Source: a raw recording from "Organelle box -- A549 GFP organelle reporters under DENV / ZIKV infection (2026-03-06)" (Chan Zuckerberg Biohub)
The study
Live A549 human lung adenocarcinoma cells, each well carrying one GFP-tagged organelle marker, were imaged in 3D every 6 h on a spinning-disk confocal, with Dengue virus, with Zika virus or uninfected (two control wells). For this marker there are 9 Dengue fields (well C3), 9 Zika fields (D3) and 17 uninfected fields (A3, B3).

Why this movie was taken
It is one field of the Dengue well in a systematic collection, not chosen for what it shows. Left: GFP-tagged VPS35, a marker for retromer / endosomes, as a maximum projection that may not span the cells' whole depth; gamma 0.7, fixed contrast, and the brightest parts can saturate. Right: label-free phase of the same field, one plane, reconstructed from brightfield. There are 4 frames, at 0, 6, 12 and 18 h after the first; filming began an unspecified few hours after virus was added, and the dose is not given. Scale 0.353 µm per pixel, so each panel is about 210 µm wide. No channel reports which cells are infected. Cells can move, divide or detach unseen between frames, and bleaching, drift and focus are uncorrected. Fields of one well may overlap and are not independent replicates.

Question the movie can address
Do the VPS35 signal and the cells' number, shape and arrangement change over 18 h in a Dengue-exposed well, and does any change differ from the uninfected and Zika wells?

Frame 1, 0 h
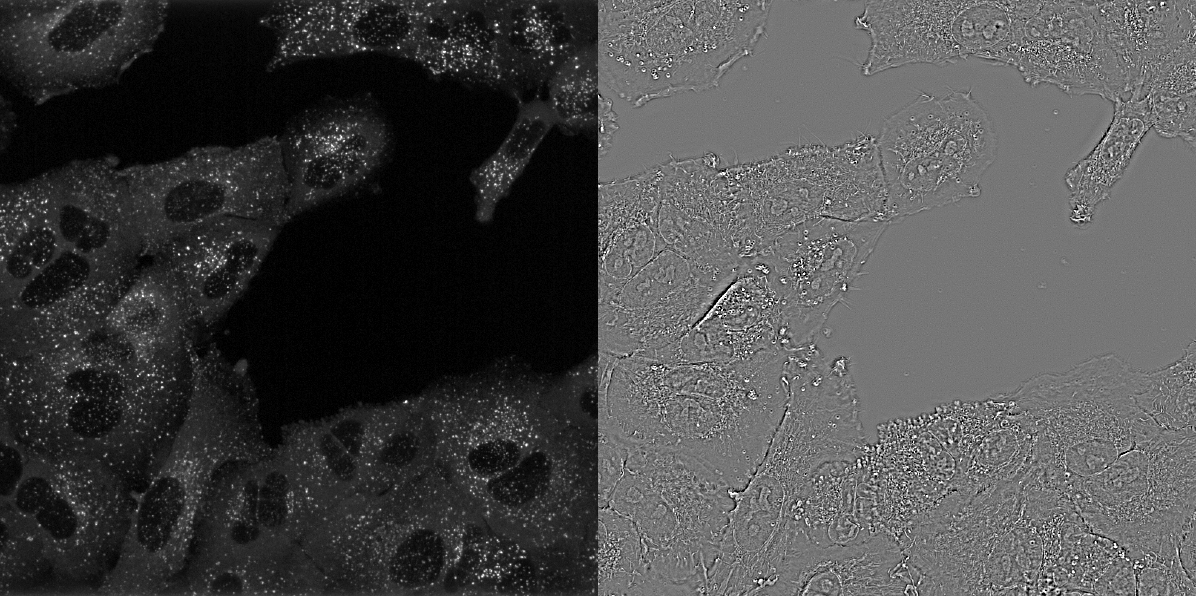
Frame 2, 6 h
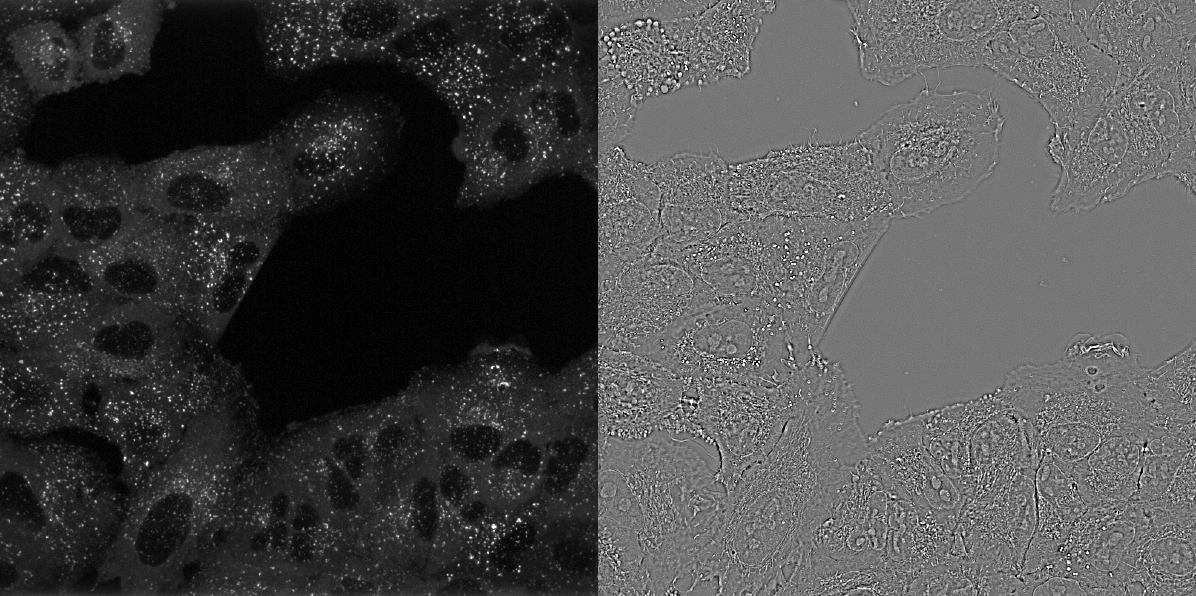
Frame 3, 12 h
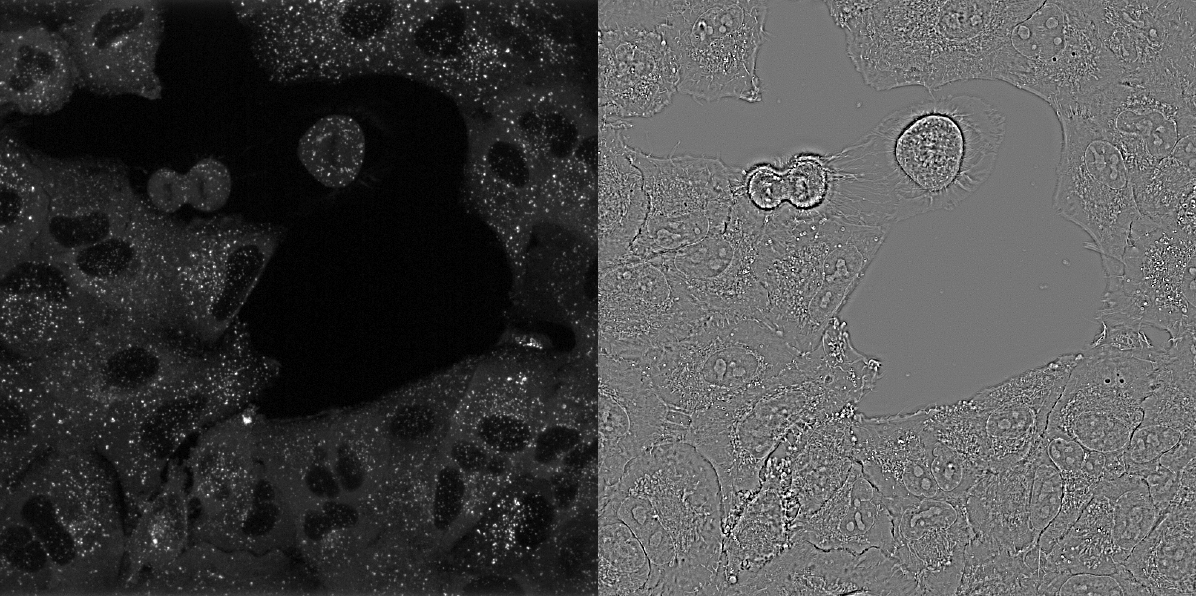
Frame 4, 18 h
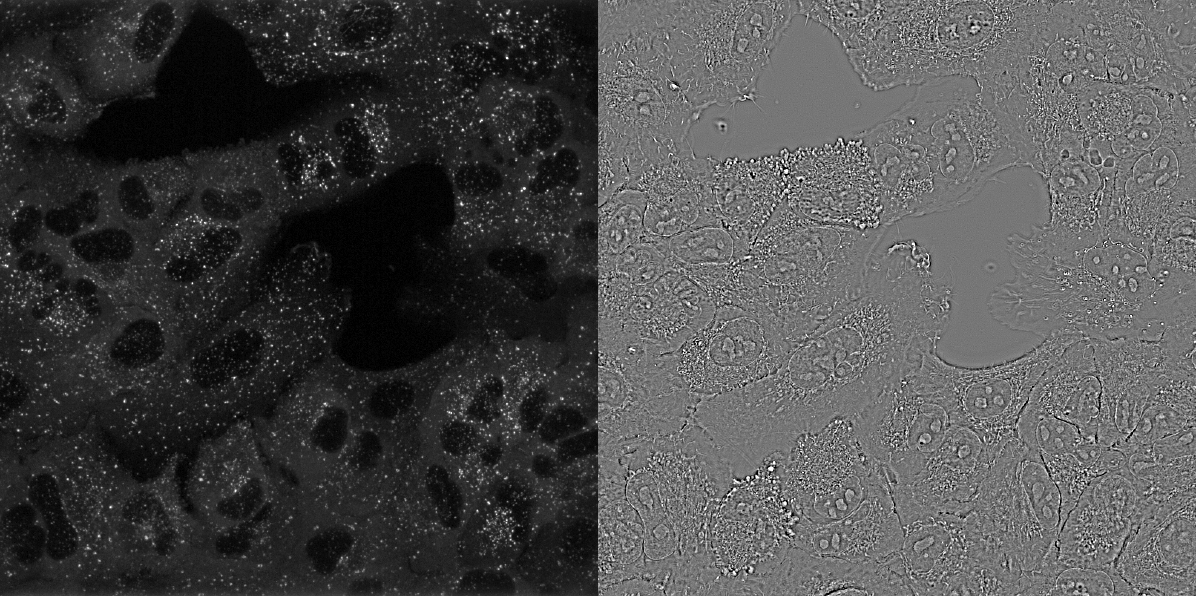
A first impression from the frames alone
VPS35 outlines large vacuoles behind a ruffle, with small dense bodies against bright VPS35 puncta later. Seen: at 6 h two round, dark-centred vacuoles about 3 µm across are rimmed by VPS35 directly behind a ruffle and appear in phase. At 12 h the vacuoles are gone, small VPS35 rings sit in a ruffled fold nearby, and bright puncta abut two small phase-dark bodies. Known: retromer is recruited to new macropinosomes in other cells. Inference: edge cells take up fluid in bulk and retromer retrieves membrane proteins from the shrinking vacuoles. The rim could be continuous coat or a few bright subdomains, which would distinguish whole-membrane recruitment from local sorting zones. The 6 h gap leaves identity between the two pairs unproven.

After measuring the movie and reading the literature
Retromer patches on large vacuoles behind a ruffle
Behind a folding cell edge, two fluid-looking bubbles about 3 µm wide carry bright patches of the recycling protein VPS35; a weaker but similar case in an uninfected well suggests ordinary bulk fluid uptake, which this movie cannot test directly.

The tests that would prove fluid uptake and membrane retrieval (fluid tracer, compartment markers, z-stack, minute-scale frames) are absent. What follows is what four frames at 6 h spacing can show.

Cells at a free edge throw up ruffles that can close around fluid. The first reader saw two vacuoles outlined by VPS35 behind a ruffle at 6 h in a Dengue-exposed well, with small VPS35-associated bodies later.

Both 6 h vacuoles are real, 2 of 2 in one cell. Each phase object coincides with a hole in the GFP signal to within about 1.5 pixels, with a VPS35 ring of 3.2-3.5 µm. Rim enrichment beats random placements in the frame (p<0.001). It survives centre and radius jitter within the local neighbourhood at p of about 0.016 or lower. The rim is patchy, varying 6- to 9-fold around the circumference. How many sectors are bright is not by itself unusual (p 0.06 and 0.31), so a continuous outline is not shown. A maximum projection could also place a separate small endosome against a vacuole.

At 12 h a fold holds crowded VPS35 whose ring shapes are near the resolution limit. The dark bodies below it are probably not dense: debris is bright in this phase reconstruction, so dark suggests fluid (inference). Descent from the 6 h pair is not shown.

One of five other movies has the same layout: in uninfected un1_2 a 4 µm vacuole dotted with VPS35 sits behind a ruffle. Its enrichment is p 0.001 in the simple test but 0.047-0.07 in the strictest. A second field of that well has a less certain case. Virus therefore seems unnecessary for the arrangement, but no frequencies were compared, so an effect of Dengue on how often it happens is untested.

Counts also speak against a general link: a VPS35-bearing vacuole accompanied 2 of about 13 hand-cropped edge folds, and 1 of 39 flagged edge sites in the main movie, many of them plain edges. Several phase vacuoles carry no VPS35.

Ordinary macropinocytosis with retromer in local zones is my best guess at about 65%; swollen endosomes unrelated to the ruffle are the main rival at 25%.

The record has no paper. Published work already places VPS35 on tubulating macropinosome subdomains in RPE-1 cells (PMC8325962), and an earlier model has retromer recruited to SNX5-positive macropinosomes (PMC2576169). What remains is an A549 snapshot. The weighting of patches toward the ruffle, in two vacuoles of one cell and scarcely in the uninfected one, is only a lead.

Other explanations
1. Swollen endosomes or other vacuoles with retromer domains, unrelated to ruffle closure: about 25%. For: VPS35 normally marks endosomes; few ruffles have vacuoles (2 of about 13); the un1_6 vacuole is not clearly at a ruffle. Against: ruffle adjacent in 3 of 4 rimmed vacuoles.
2. Chance overlap of separate puncta in projection: about 6%. For: V1 is only p 0.010-0.016 in its local neighbourhood, and sector coverage is not unusual. Against: V1 and V2 each pass every rim-minus-centre test of; two others (un1_6 frame 3, DENV_3 frame 4) had 0 of 12 bright sectors. A separate endosome touching the vacuole cannot be excluded.
3. Dengue-induced vacuolation: about 3%. Against: similar uninfected case. Infection of this cell is unknown and no rates were compared, so a change in frequency is untested.
4. Misregistration or saturation: about 1%; GFP holes and phase rings coincide.

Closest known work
PMC8325962 (opened, matched passages), nearest: RPE-1 cells; JIP4-positive tubulating macropinosome subdomains contain VPS35 (immunostained, fixed), F-actin and VAMP3. Same: VPS35 in local zones on vacuoles. Differs: proven macropinosomes, other cell type. Left as new: only a live GFP-VPS35 plus label-free snapshot in A549 cells, with identity inferred.
PMC2576169 (opened, passages): SNX5-positive new macropinosomes 0.5-5 µm; its concluding model has them recruit EEA1 and retromer. Differs: macrophages/HEK, SNX5.
PMC2966440 (opened, passages): SNX-PX-BAR proteins; the only retromer match was a reference.
PMC4231307, PMC8236918 (opened): no passage matched the words searched.
PMC8355319 (abstract only): ruffles forming macropinosomes.

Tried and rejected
First phase-ring fit locked onto the smallest radius; replaced in a check. First joint detector recovered V1 and V2 but filled with edges. Mask cross-correlation for registration hit its search limits. Counts of isolated dark bodies missed the known 12 h bodies, so their zeros mean nothing. The ring detector in a check recovers V1 and both uninfected cases but not V2 in its top 30. The edge-site census found the 6 h ruffle but flagged 196 sites, many not ruffles; only the 39 main-movie sites and one other were displayed, so rates between wells cannot be given. The rim/centre ratio can reach p 0.02 for a vacuole with no rim (un1_6 frame 3) because the centre is empty, so I rely on the difference.

